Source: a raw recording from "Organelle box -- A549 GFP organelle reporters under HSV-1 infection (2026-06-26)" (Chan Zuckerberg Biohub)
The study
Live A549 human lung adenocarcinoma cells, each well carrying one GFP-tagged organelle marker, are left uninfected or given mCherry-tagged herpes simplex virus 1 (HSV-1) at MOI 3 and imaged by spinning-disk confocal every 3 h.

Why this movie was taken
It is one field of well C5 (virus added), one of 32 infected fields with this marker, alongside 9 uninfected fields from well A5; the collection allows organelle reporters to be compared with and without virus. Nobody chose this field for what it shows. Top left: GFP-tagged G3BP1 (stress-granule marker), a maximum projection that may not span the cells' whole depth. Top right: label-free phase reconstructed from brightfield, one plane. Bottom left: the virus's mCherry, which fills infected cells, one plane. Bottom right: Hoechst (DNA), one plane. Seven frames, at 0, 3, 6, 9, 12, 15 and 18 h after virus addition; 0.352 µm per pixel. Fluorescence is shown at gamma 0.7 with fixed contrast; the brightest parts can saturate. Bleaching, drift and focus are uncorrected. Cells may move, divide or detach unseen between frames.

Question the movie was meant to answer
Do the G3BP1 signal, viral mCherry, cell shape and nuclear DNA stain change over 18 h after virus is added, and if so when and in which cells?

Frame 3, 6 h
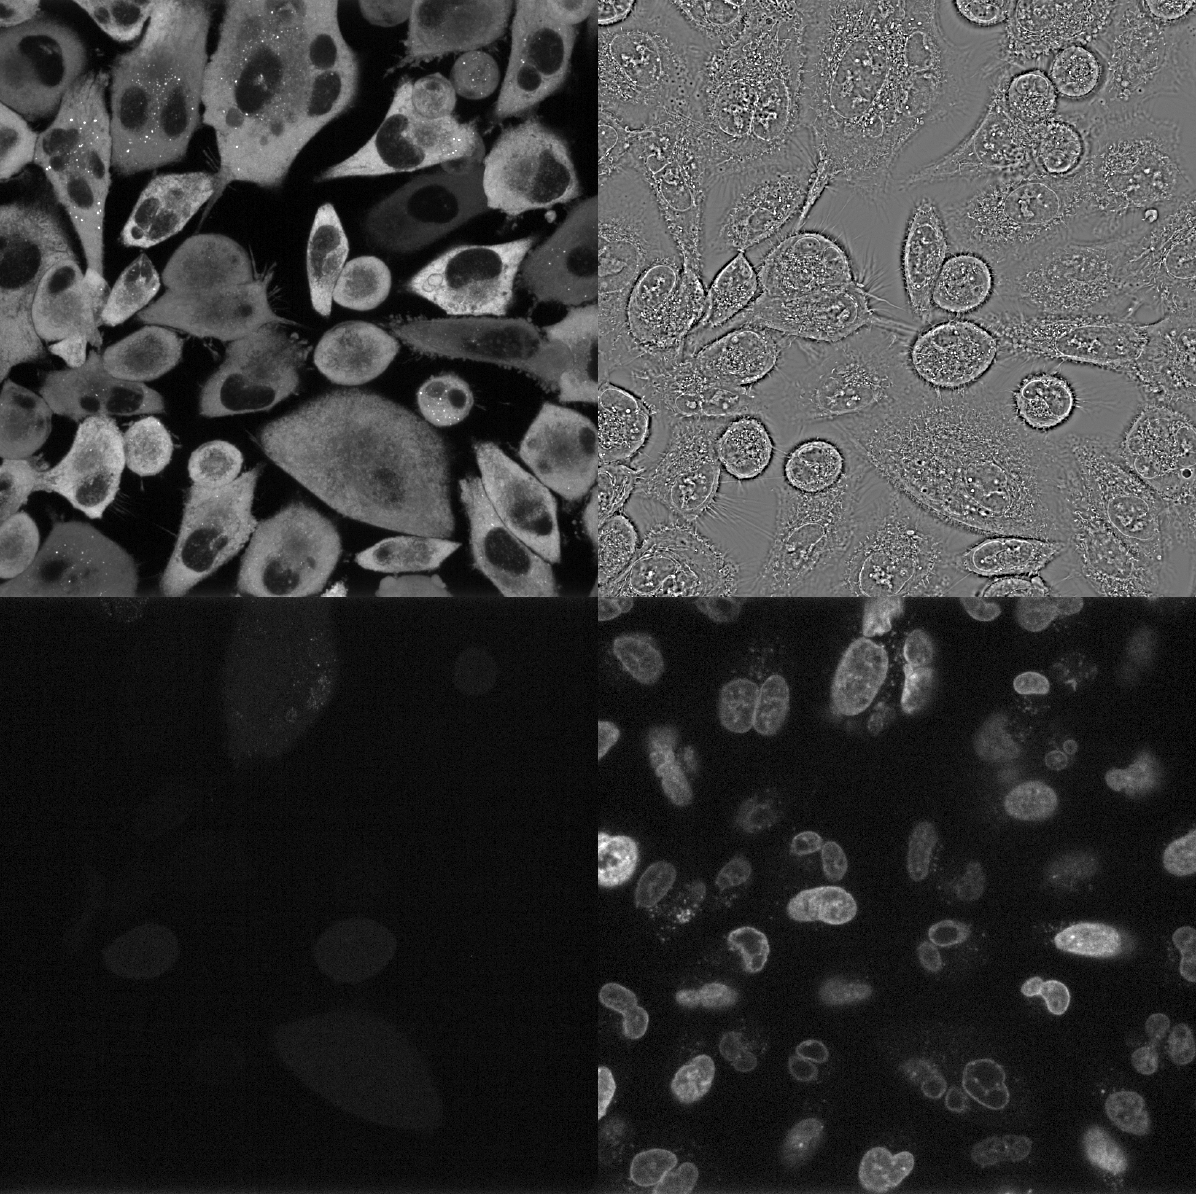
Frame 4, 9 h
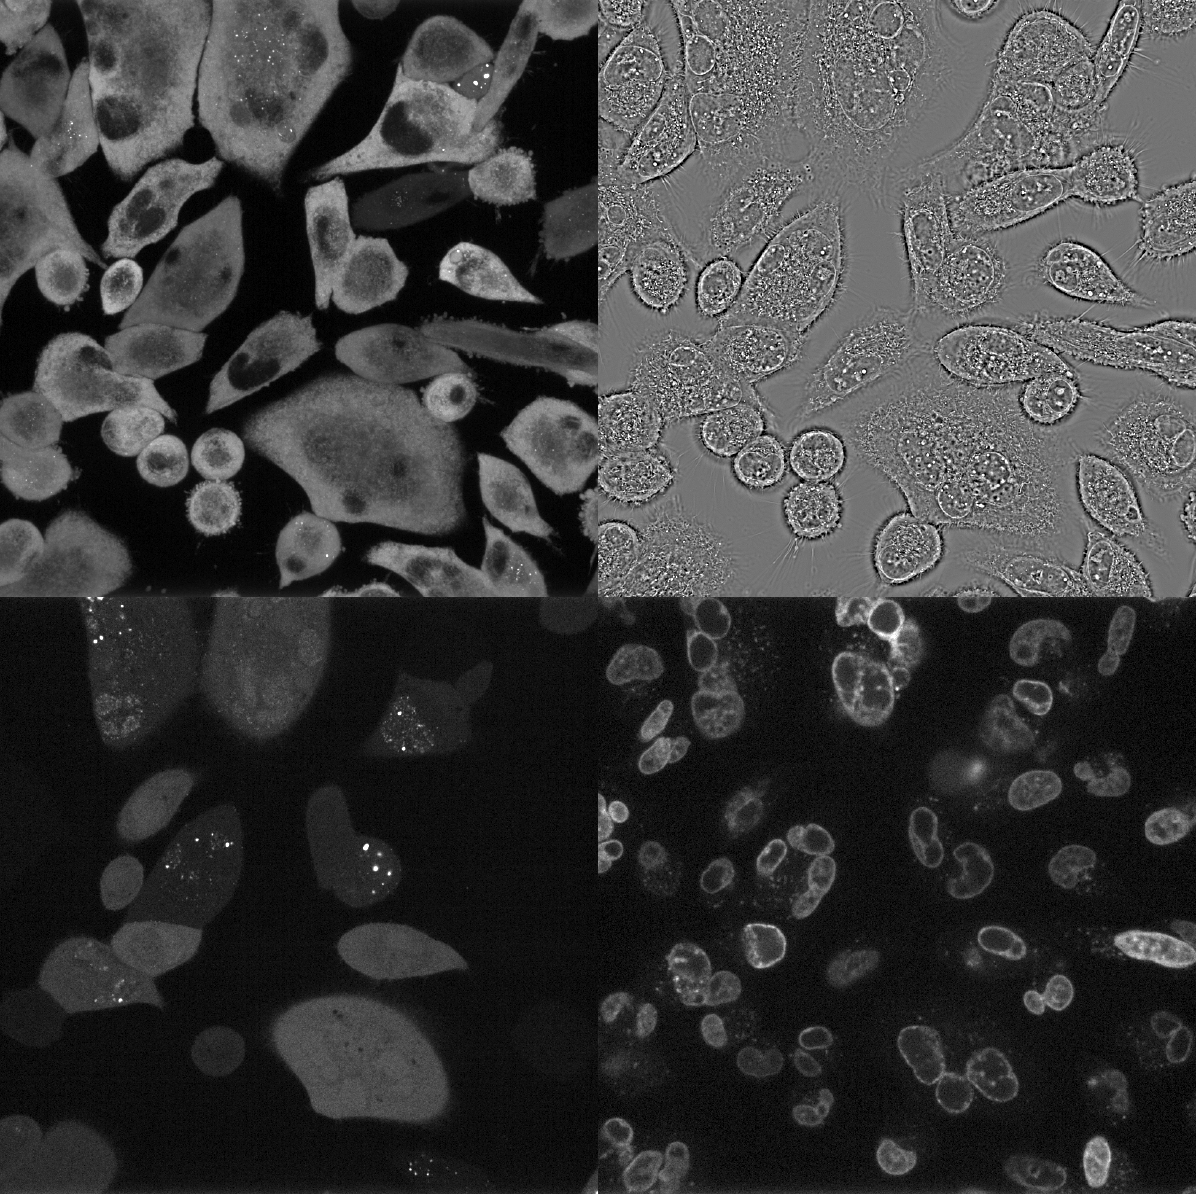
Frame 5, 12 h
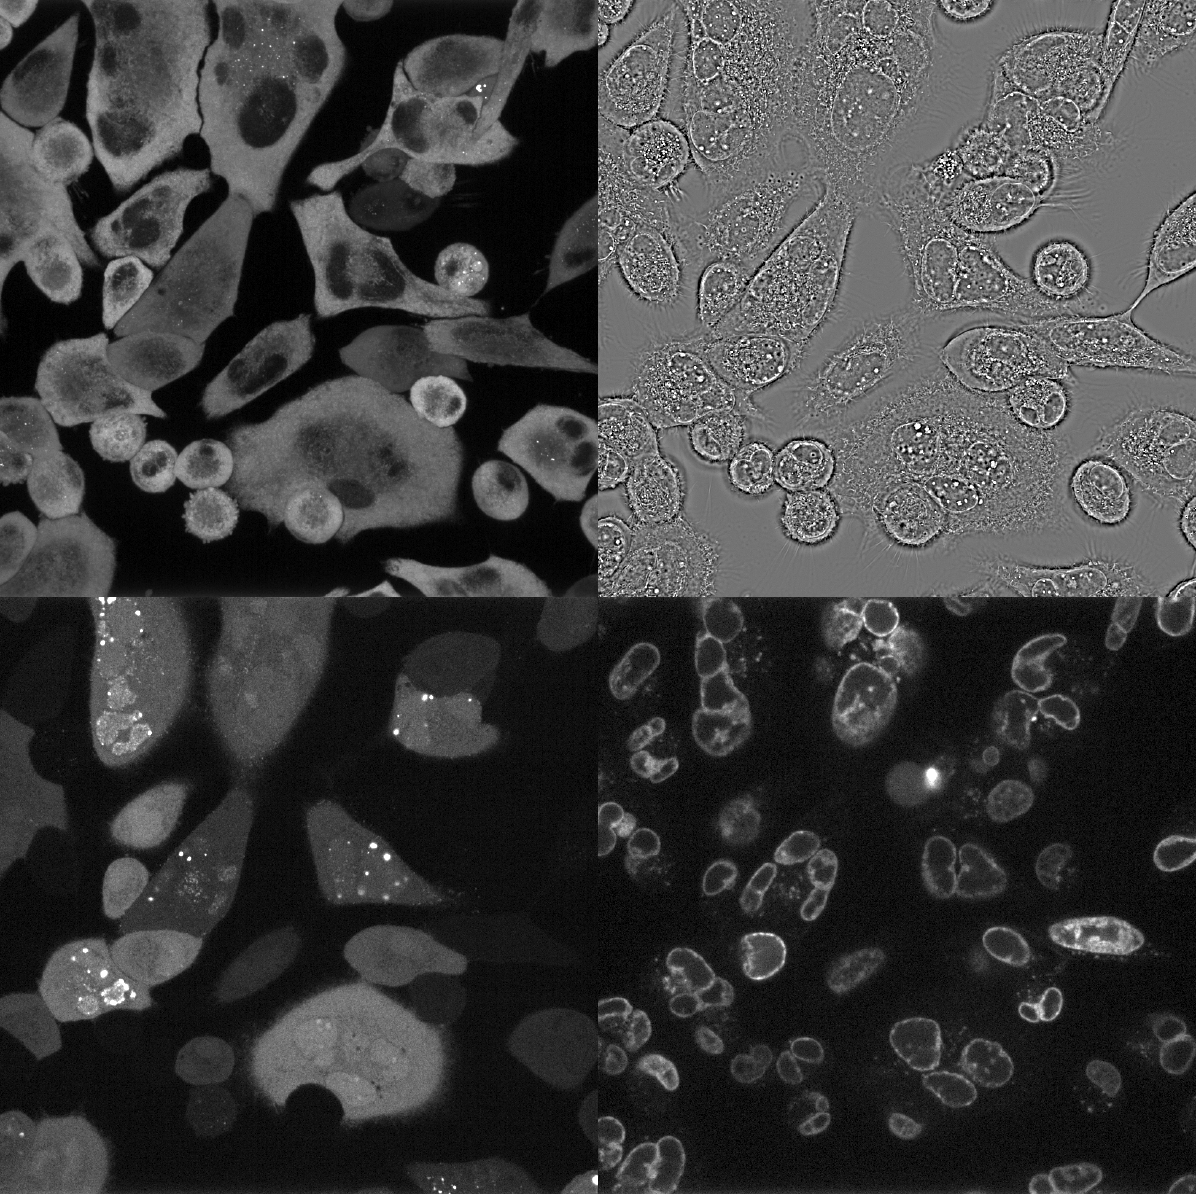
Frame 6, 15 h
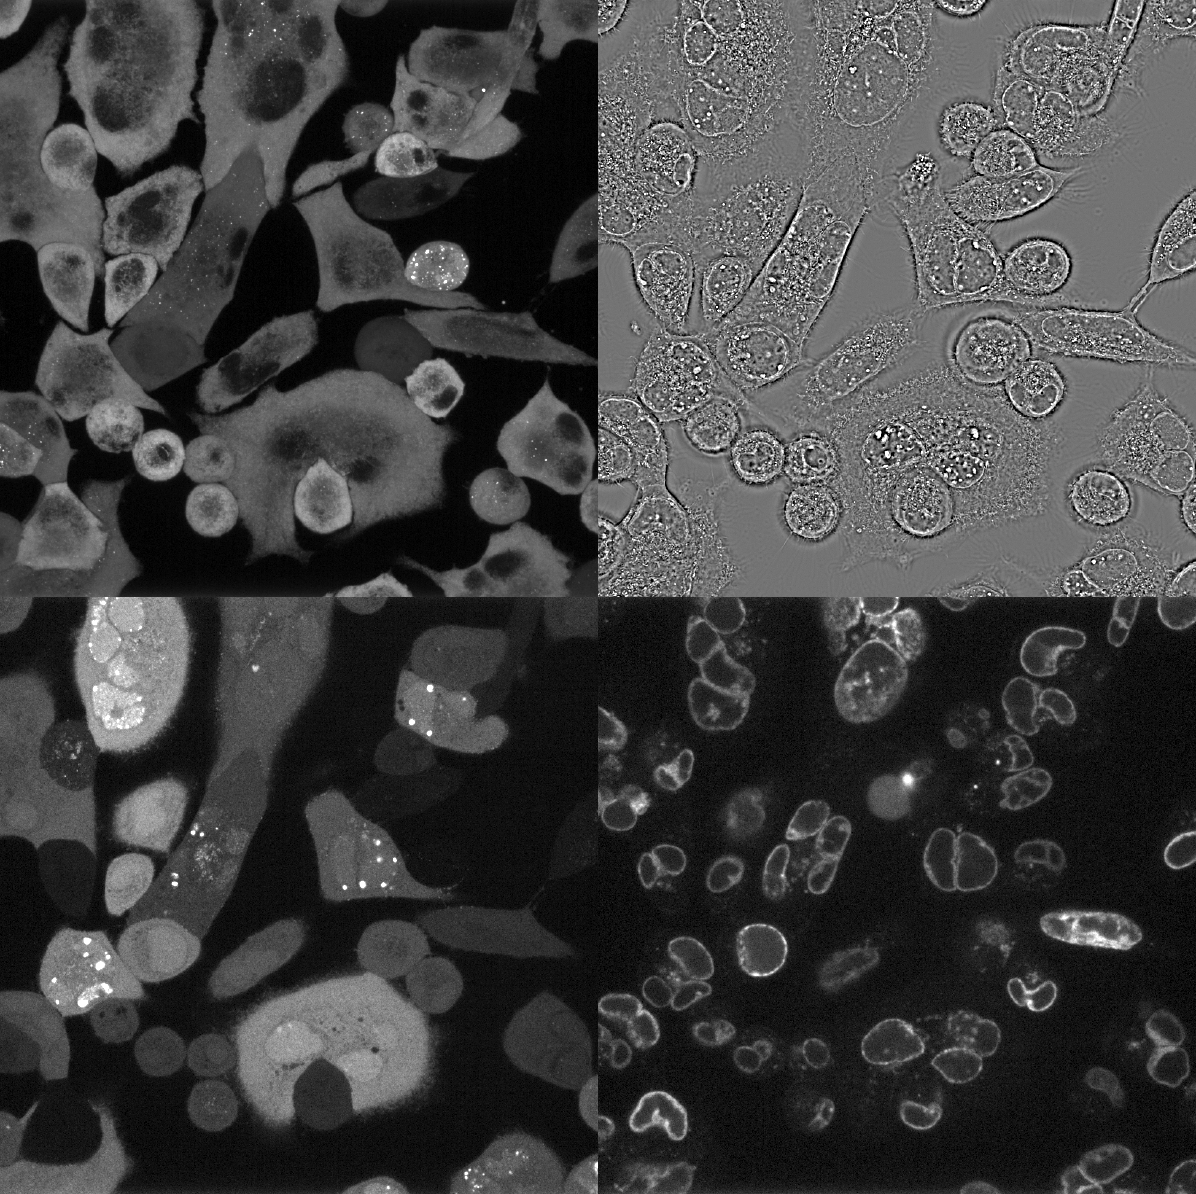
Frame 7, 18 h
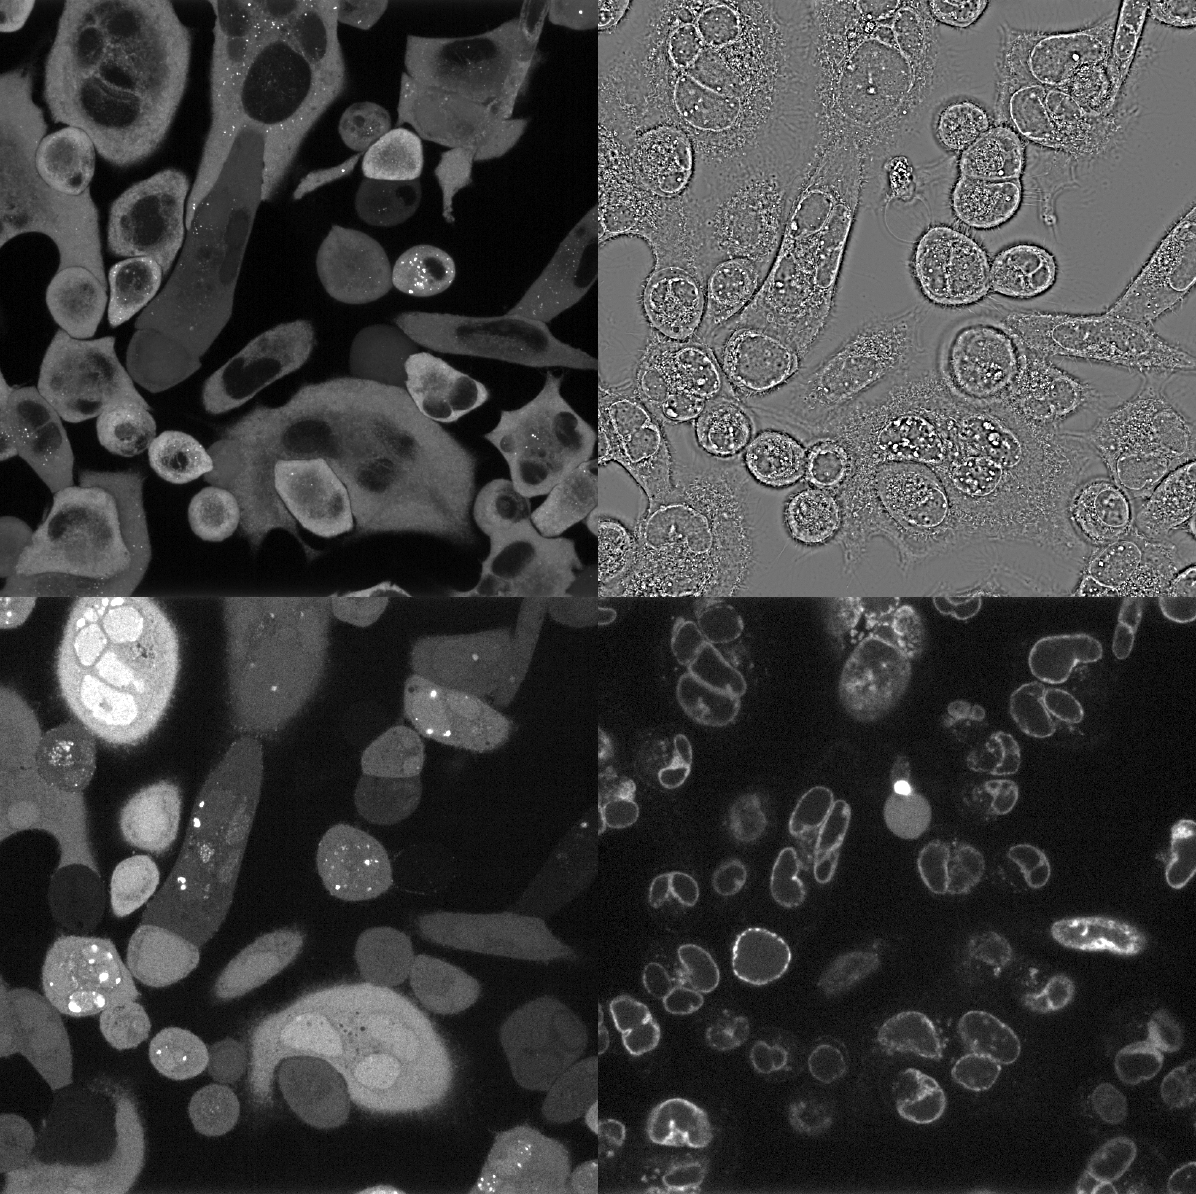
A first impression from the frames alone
Strongest G3BP1 granules build and coarsen in a cell that barely expresses the viral reporter. Seen: the cell is angular with faint specks at 9 h and rounds up by 12 h. Its puncta are more numerous at 15 h, then fewer, larger and brighter beside a sharp round void at 18 h. mCherry stays just above background, although the notes report marginated chromatin. Known: HSV-1 antagonists such as ICP34.5, Us11 and vhs restrain the PKR-eIF2α response. Inference: the infection may have reached genome replication but stalled before enough late antagonists were made, so condensates persist and fuse. Alternatively, stalled translation itself keeps both reporter and antagonists low, or the cell is dying from another stress.

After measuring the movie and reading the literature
Stress-protein clumps mark areas with little virus signal
In a dish given herpes simplex virus, one rounded lung cell built up bright clumps of a stress-granule protein while its virus reporter stayed very dim, and at 18 h in 4 of 4 infected fields such clumps were denser in virus-dim than in virus-bright cell area.

G3BP1 is normally diffuse and condenses when translation is arrested or RNA sensors fire. Missing tests come first: no per-cell census matched for rounding, and no stain for phospho-eIF2a, viral proteins or granule type. The mechanism is therefore untested.

What is seen in the flagged cell: it is spread at 0-6 h, tapered at 9 h and round by 12 h, with a vesicle-like disc linking 6 to 12 h. Granules number 3, 7, 26 and 20 at 9, 12, 15 and 18 h, and excess GFP rises from 0.8% to 11.6% of the cell's total. Coarsening depends on threshold, brightness saturates, and the 'void' is a nuclear lobe. It leads its field by excess GFP at 15 and 18 h, not by spot count. mCherry is within noise at 9-12 h and just above every null disc at 15-18 h; neighbour glare may add to it. Marginated chromatin makes infection likely (inference).

The pattern is wider. At 18 h the strict detector gives 0.32-0.65 spots per 1,000 cell pixels in 4 of 4 infected fields and 0.07-0.08 in 2 of 2 uninfected fields, which share one well. Spots are 2.9 to 5.7 times denser in low- than high-mCherry area in 4 of 4 infected fields at 18 h; at 15 h all four agree in direction and 3 of 4 reach p<0.05. These p values are approximate.

Against a simple rule: C5_3 shows no such relation at 12 h, several bins are non-monotonic, and high-mCherry area usually still exceeds the uninfected level. Two earlier detectors saw no infected-uninfected difference because they marked texture.

Stall is only one account. Of five hand-picked granular cells, mCherry rose at least tenfold in two between 12 and 18 h; granules fell in one and were strongest in the other. Three stayed dim, one with uncertain identity. The target's fate after 18 h is unknown.

Projection could have contributed: GFP is a maximum projection while mCherry is one plane, so thick cells stack granules and off-plane parts look dim. This can mimic coarsening and inflate the field-wide relation; it is unlikely to create the granules, since other round cells are smooth. The 3 h spacing hides dissolution and identity swaps.

The nearest opened paper (PMC4810271) says HSV-1 F and KOS do not accumulate stress granules whereas vhs-defective virus does; PMC6570482 places antiviral responses in low-expressing cells. RNase L-dependent bodies in A549 look alike. What remains new is the joint live measurement, with virus genotype unstated and one key paper unread.

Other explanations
1. Stall by PKR-eIF2a or too few antagonists (first reader). For: target has marginated chromatin yet mCherry only 0.006 at 18 h; 3 of 5 tracked cells stay dim. Against: 2 of 5 progress; no translation or antagonist readout; film ends at 18 h. ~30% for the target; overlaps with the best explanation.
2. RNase L-dependent bodies instead of stress granules. For: the only G3BP1 foci in wild-type A549 after poly(I:C), spherical and fusing. Against: some foci here exceed 1 um2; not stained. ~40% for identity; not exclusive.
3. Dying cell or other stress. For: rounding; B5_7 granular cell with mCherry ~0. Against: target persists to 18 h with a viral-type nuclear rim. ~15%.
4. Geometry. GFP is a maximum projection and mCherry one plane: thick round cells stack more granules per pixel, and cell parts off the mCherry plane read as dim. For: not matched or tested. Against: smooth round cells in the same fields; the Hoechst plane cuts the target's nucleus. ~15% for a substantial share of the field-wide relation; unlikely to create the target's granules.
5. Light, handling or well effect. Against: 2 of 2 uninfected fields stay at 0.04-0.08 at 12-18 h. For: both come from the only uninfected well, and their cells are brighter and less rounded, which could hide spots. ~10%.

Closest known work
Nearest opened: PMC4810271 (passages), a review: SGs do not accumulate after HSV-1 F or KOS, whereas vhs-defective HSV-1 gives spontaneous SGs late. Same: HSV and SG markers. Differs: here a tagged HSV-1 of unstated genotype, live, with granules in a low-reporter subset. If the virus is vhs-defective, the granules would be expected.
PMC6570482 (opened, passages): live imaging and scRNA-seq; antiviral programme in rare, abortively infected low-expressing fibroblasts. Differs: transcripts, not granules.
PMC6821131 (opened, passages): vhs limits dsRNA; vhs-null virus activates PKR and forms SGs in restrictive cells. Differs: mutant virus.
PMC12011305 (opened, passages): PKR hyperactivation by HSV-1 without ADAR1, including A549. No granule result in the passages read.
PMC7008361 (opened, passages): RNase L-dependent G3BP1 bodies in A549 after poly(I:C), not HSV.
PMC13426940 (abstract only): adenovirus mutants form SGs or RLB-like granules.
PMC6052315 (SGs and HSV-1 vhs; not in the open collection): most relevant paper not read.
Left as new: G3BP1 and viral reporter followed together in the same live cells, with granules denser at low reporter at 18 h in 4 fields.

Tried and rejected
Two earlier spot detectors scored uninfected cytoplasm as high as infected fields and so went against the infected-uninfected difference; they were rejected because they marked texture and membrane edges. The strict annulus detector is conservative: 0, 2, 8 and 5 target spots at 9, 12, 15 and 18 h, where granules are plainly visible, so target counts come from a check. Watershed of the target merged neighbours; its areas were not used. Removing most of the absolute brightness cut kept the mCherry relation. A sixth movie could not be opened. Granule oscillation rests on one cell at 3 h spacing and is not claimed. A per-cell census matched for rounding was the main missing test and was not run within the call limit.

